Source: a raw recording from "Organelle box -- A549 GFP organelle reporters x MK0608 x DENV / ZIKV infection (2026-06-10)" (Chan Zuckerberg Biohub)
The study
Live A549 human lung adenocarcinoma cells carry one GFP organelle marker and one mCherry virus reporter. Wells combine dengue, Zika or no infection with MK-0608, an inhibitor of viral genome replication, or its solvent DMSO.

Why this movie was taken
It is one of nine fields of the uninfected, drug-treated well (MK-0608, 30 µM), a control for the drug without virus. Top left: GFP-TOMM20, marking the mitochondrial outer membrane. Top right: label-free phase, one plane. Bottom left: mCherry pAL40, a dengue infection sensor; from general knowledge, such sensors are anchored in the endoplasmic reticulum and move into the nucleus once the viral protease cuts them. Bottom right: merge, GFP green, mCherry magenta. Four frames, at 0, 6, 12 and 18 h after the first; when the drug was added is not stated. Scale 0.352 µm per pixel. GFP is a maximum projection that may miss part of the cells' depth. Display uses gamma 0.7 and fixed contrast, so the brightest parts can saturate. Bleaching, drift and focus are uncorrected, and cells can move, divide or detach unseen between frames.

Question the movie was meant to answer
In uninfected cells given the drug, what do the mitochondria, the sensor signal and the cell layer look like over 18 h, and does anything change?

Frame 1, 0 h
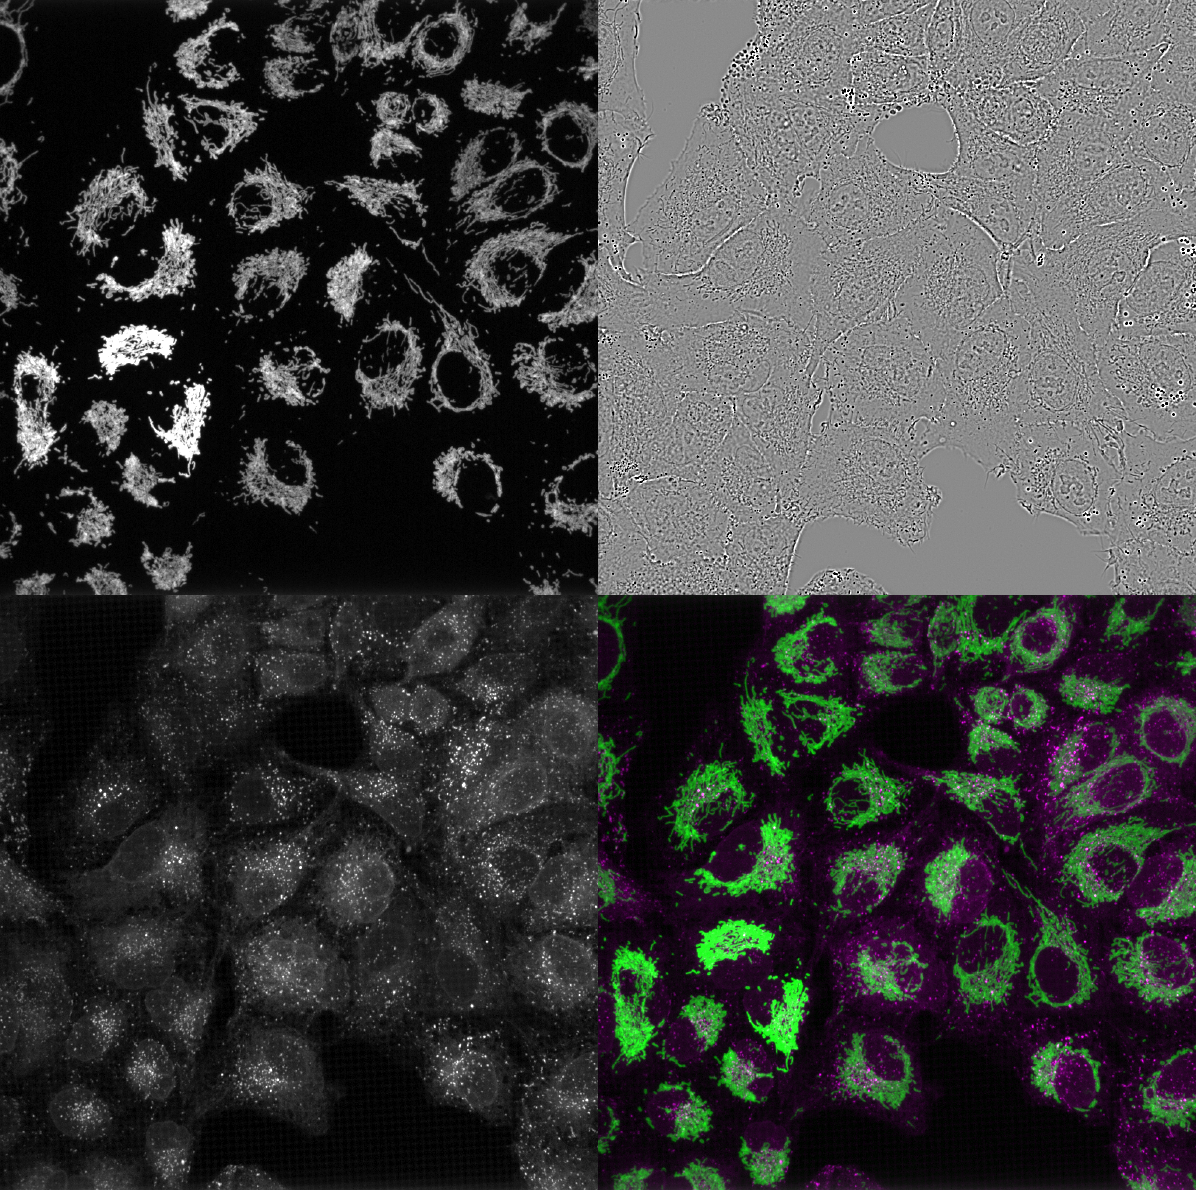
These A549 lung epithelial cells form a spread, nearly continuous sheet with a few cell-free gaps, and they look healthy: the cells are flat, with visible nuclei and nucleoli in phase, and no widespread rounding or blebbing.

TOMM20, part of the outer-membrane import receptor, outlines mitochondria that constantly fuse, divide and travel along microtubules. Here most are slender tubules packed around or to one side of the nucleus, with a few strands reaching into a narrow extension. Such networks argue against widespread fragmentation. A few cells are far brighter, probably because they express more GFP-TOMM20; their saturated signal hides detail.

The dengue sensor should stay on the endoplasmic reticulum without viral protease. It shows a dim cytoplasmic haze plus many puncta, often clustered near the nucleus, and no strong nuclear accumulation. Faint signal over some nuclei could be membrane above or below them. The puncta may be lysosomes holding acid-resistant mCherry, but no marker identifies them.

MK-0608 is a nucleoside analogue that blocks viral RNA synthesis. Some related 2′-C-methyl nucleosides are also used by mitochondrial RNA polymerase, so mitochondria are a sensible place to look for side effects. Without knowing when the drug was added, this frame is a reference, not a pre-drug baseline.

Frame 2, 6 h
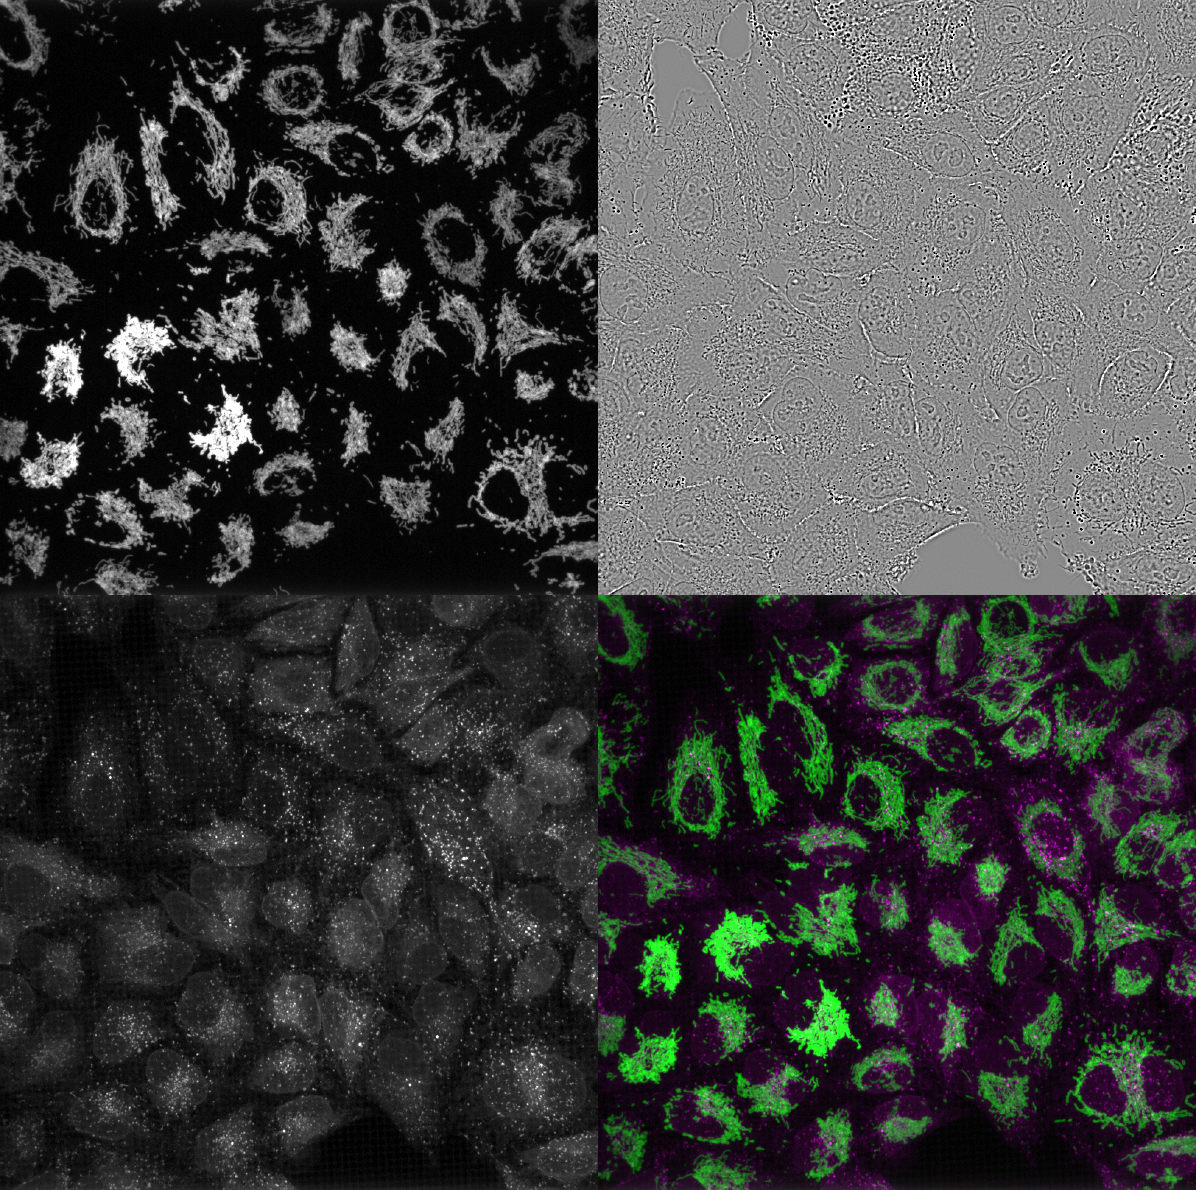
The epithelial sheet is closing its gaps: cell-free area falls from roughly 9% of the field to about 2%. Cells now cover the rounded upper-central opening, and the gaps at the upper and lower edges have shrunk. A549 cells crawl into free space and keep dividing, so spreading, migration and proliferation probably all contribute. More cells with separate mitochondrial networks occupy the field, but without intermediate frames or a clear mitosis, divisions cannot be separated from cells moving in or drift.

Mitochondria remain largely tubular. In the lower half, many networks are compact beside the nucleus, with short tubules and scattered fragments, while cells higher up keep long, aligned strands. The same contrast between the two halves was already present at 0 h, and alignment of mitochondria in the lower half has barely changed, so this looks like a standing difference between neighbourhoods rather than new fission. Crowding into smaller footprints could contribute. Near the lower right, two nuclei flank one mitochondrial mass, either a binucleate cell or close neighbours.

The sensor keeps its cytoplasmic haze and puncta without clear nuclear accumulation, as expected without viral protease. The haze holds steady, but the puncta are somewhat dimmer, through bleaching, turnover, dilution or focus.

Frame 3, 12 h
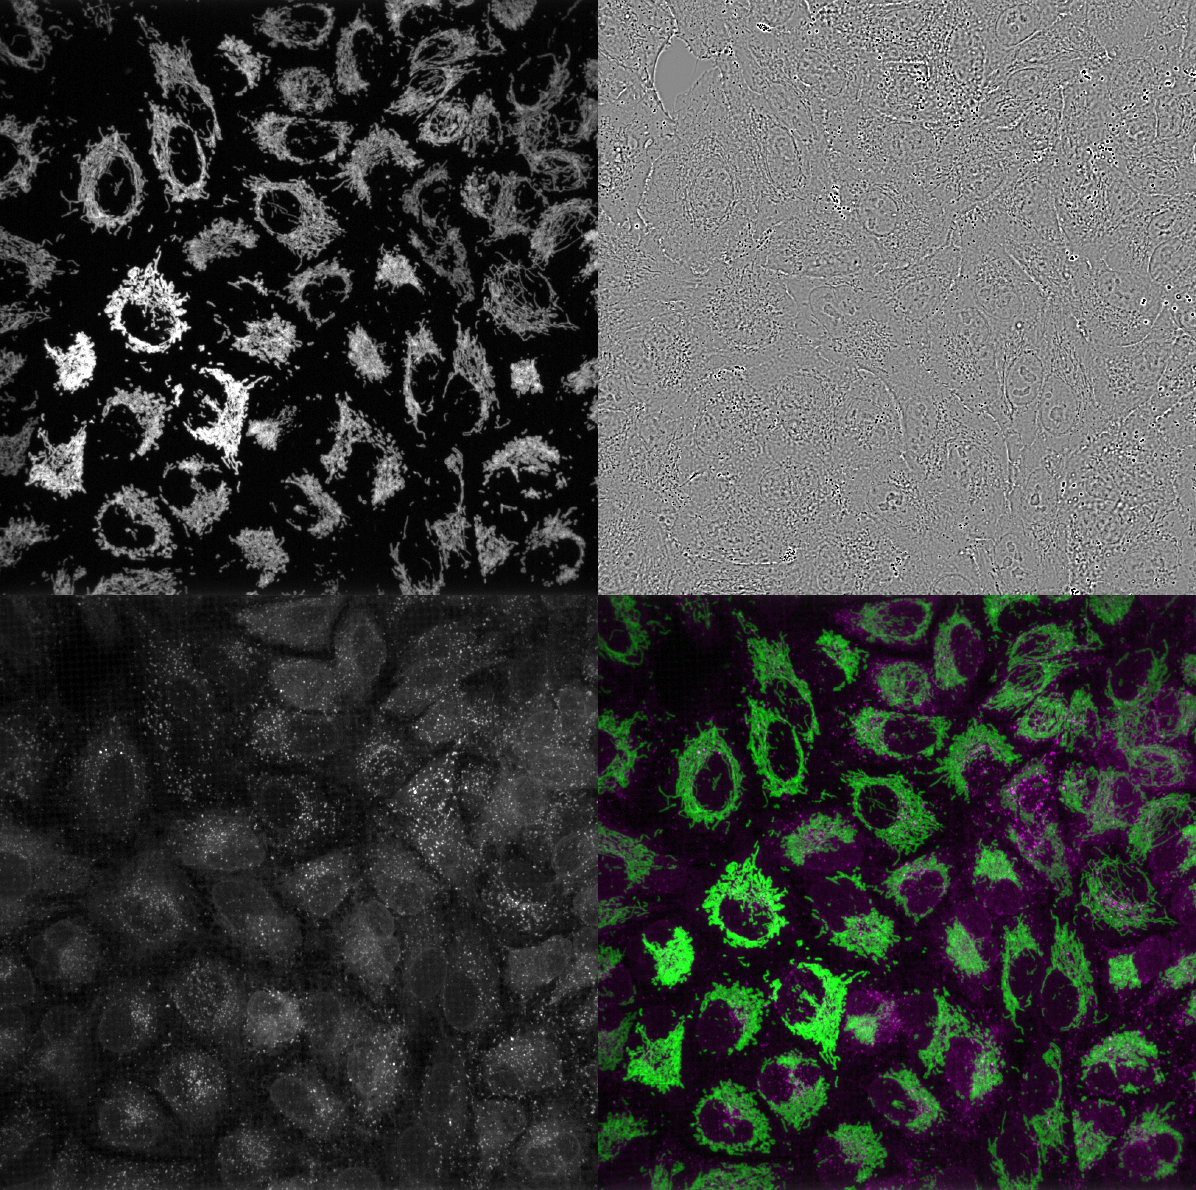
The epithelial sheet is now almost confluent: the lower gap has closed and only a small, smooth-edged hole remains near the top, well under 1% of the field. Spreading and crawling cells probably sealed it, with growth possibly contributing. Cells still lie flat, without widespread rounding, so the drug is not visibly toxic to the layer here.

Mitochondria have rearranged within cells more than they have changed in kind. The four very bright TOMM20 cells stay grouped, so they are probably the same cells. One that held its network to one side of the nucleus now has mitochondria encircling it, and two of the four have spread over a larger area, as if preparing to divide or simply flattening. Arcs and rings in lower neighbours were also present earlier, so they do not by themselves show that compaction is reversing. Short rods and small ring-like pieces are visible in lower cells while several upper cells keep long filaments, but the lower half as a whole is no more fragmented than at 6 h. Ongoing fusion and fission that roughly balance would give this picture.

The sensor remains cytoplasmic and punctate, without clear nuclear accumulation. Its puncta have dimmed further while the haze has not, so the change lies mainly in the compartments holding the puncta, or in focus on them, rather than in the diffuse pool.

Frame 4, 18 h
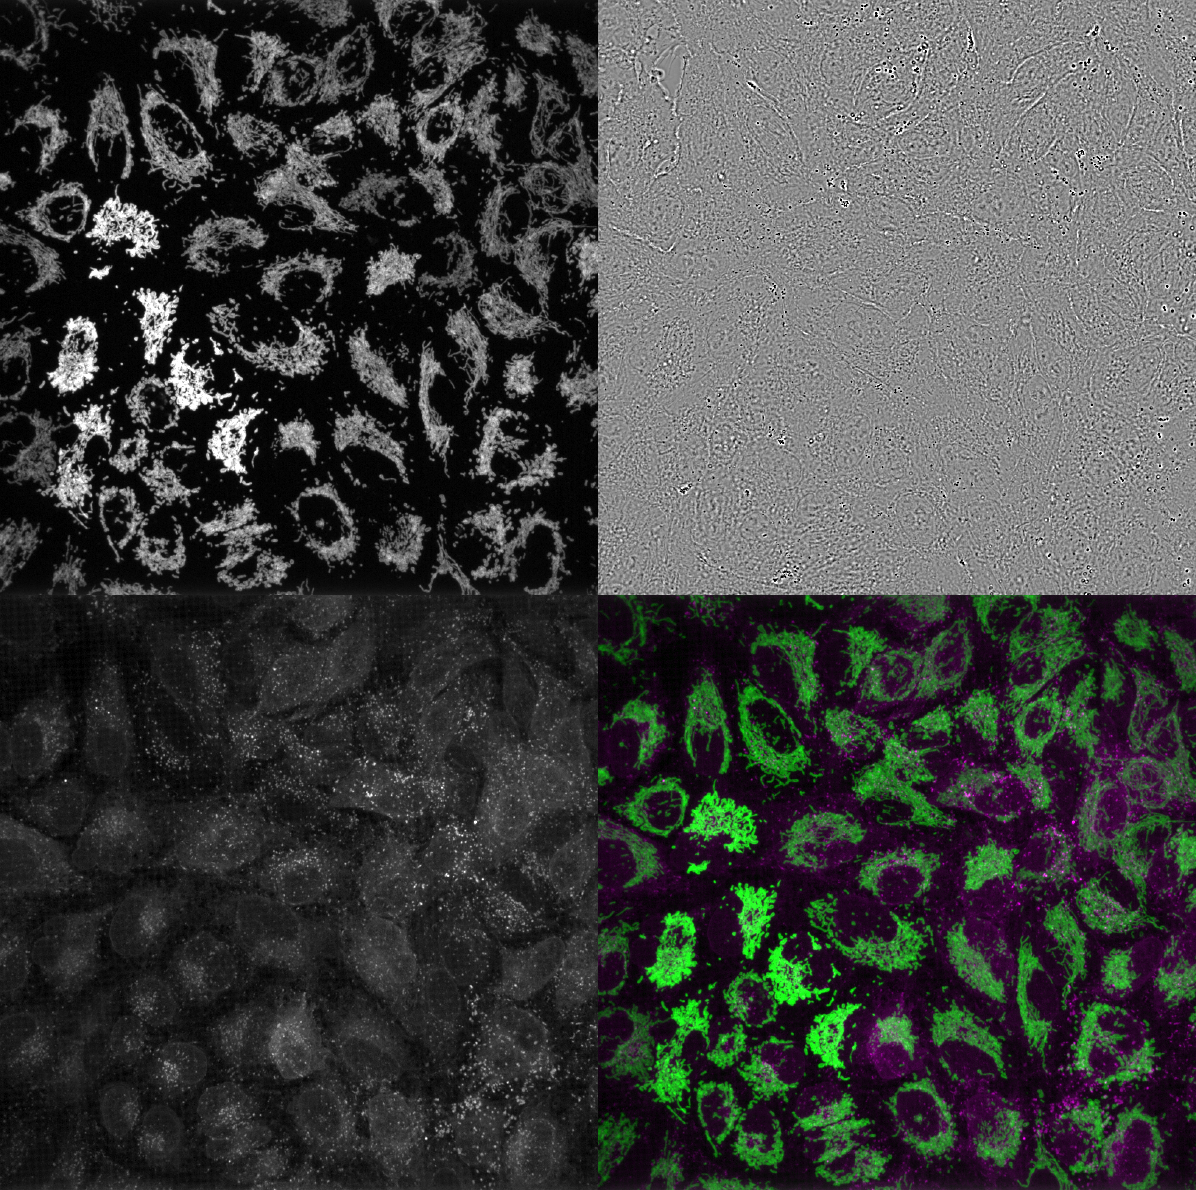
The epithelial sheet has nearly sealed its last hole, leaving a small irregular remnant, and it is getting more crowded. About six very bright TOMM20 cells now stand where there were four. Where the two largest of them lay at 12 h, four smaller ones now stand, each with roughly half to two thirds of the earlier mitochondrial area. Daughters inherit their parent's expression level, so two divisions are the likely explanation, although no mitosis is caught and a cell entering the field could also add to the group. This suggests the drug has not stopped growth.

Mitochondria form short rods and granules in many lower cells and long filaments in several cells at upper right, and no general collapse appears. The lower half has hardly changed, while the upper half has become slightly less aligned, so the two are now more alike. Crowding of cells into smaller footprints could do this. The drop is small and similar to that in one of two uninfected DMSO fields, so it gives no evidence of a drug effect. The mitochondrial images stay sharp, making lost focus a weak explanation.

Sensor puncta remain scattered on the right, much as at 12 h, with a loose group of large ones near the lower right; many lower-left cells keep them clustered beside the nucleus. The sensor still shows no clear nuclear accumulation, consistent with no viral protease. The layer shows no widespread rounding or detachment, although phase contrast is too soft in this frame to judge most nuclei.

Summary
A549 cells form a motile epithelial sheet that fills free space by spreading, crawling and dividing. Cell-free area fell from roughly 9% of the field at 0 h to about 2% at 6 h and well under 1% at 12 h, with just a remnant at 18 h. The cells became more crowded. The very bright TOMM20 cells numbered about four until 12 h and six at 18 h, when four smaller cells stood where the two largest had been. That fits two divisions, although no mitosis was caught.

Fusion, fission and transport along microtubules continually reshape mitochondria. Individual networks changed from compact to arc or ring, but tubular networks persisted throughout. Lower cells had shorter, less aligned mitochondria from the start and changed little. Upper cells began with more long filaments and became slightly less aligned by 18 h, though several at upper right kept them. The sensor stayed cytoplasmic and punctate, consistent with no viral protease to release it from the endoplasmic reticulum. Its haze held steady, while the brightest puncta lost about 40% of their contrast.

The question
The movie answers this partly. Treated, uninfected cells kept a flat layer that filled its gaps, with no widespread rounding or detachment in any frame, although soft phase contrast at 18 h hides most nuclei. Mitochondria showed no general collapse and no clear shift to fragments. Their small loss of alignment was matched in one of two uninfected DMSO fields and nearly absent in the other, so there is no evidence that the drug caused it. The sensor did not accumulate in nuclei; where it could be measured, nuclei held about 0.7–0.8 of the surrounding signal. The sensor can respond: in a dengue-infected DMSO field with the same display settings it filled most nuclei by 6 h. Punctum dimming also occurred in DMSO, so it need not be a drug effect. One well per condition, an unknown time of drug addition and six-hour gaps leave subtle or brief effects untested.

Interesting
First, mitochondrial shape differs between neighbourhoods: longer, aligned filaments in upper cells and shorter pieces in lower ones, clearest at 0–6 h and narrower by 18 h. Local density or clonal differences could cause this. I am moderately sure of the pattern, not its cause. Measure network length against local density in z-stacks from drug and DMSO wells.

Second, very bright TOMM20 cells stay grouped and increase in number, and several have clumped networks. They may be sister cells inheriting high expression, and excess marker may itself promote clumping. Kinship is likely; the clumping effect is uncertain because saturation hides detail. Track them every 10 minutes with unsaturated exposure, and compare networks in sorted low and high expressers using a TOMM20-independent dye.

Third, sensor puncta dim while the haze does not. The brightest puncta lost roughly 35–41% of their contrast over 18 h in three fields of this well, against 20–29% in two DMSO fields. If the puncta are lysosomes, faster turnover or reduced delivery of the sensor could explain this; bleaching, focus or dilution by growth could too. Confidence that they dim is moderate, and that the drug matters is low, because the fields of each well are not independent. Image LysoTracker or LAMP1 with the sensor in replicate wells, with and without drug, using sparse and dense exposure schedules to separate bleaching from turnover.

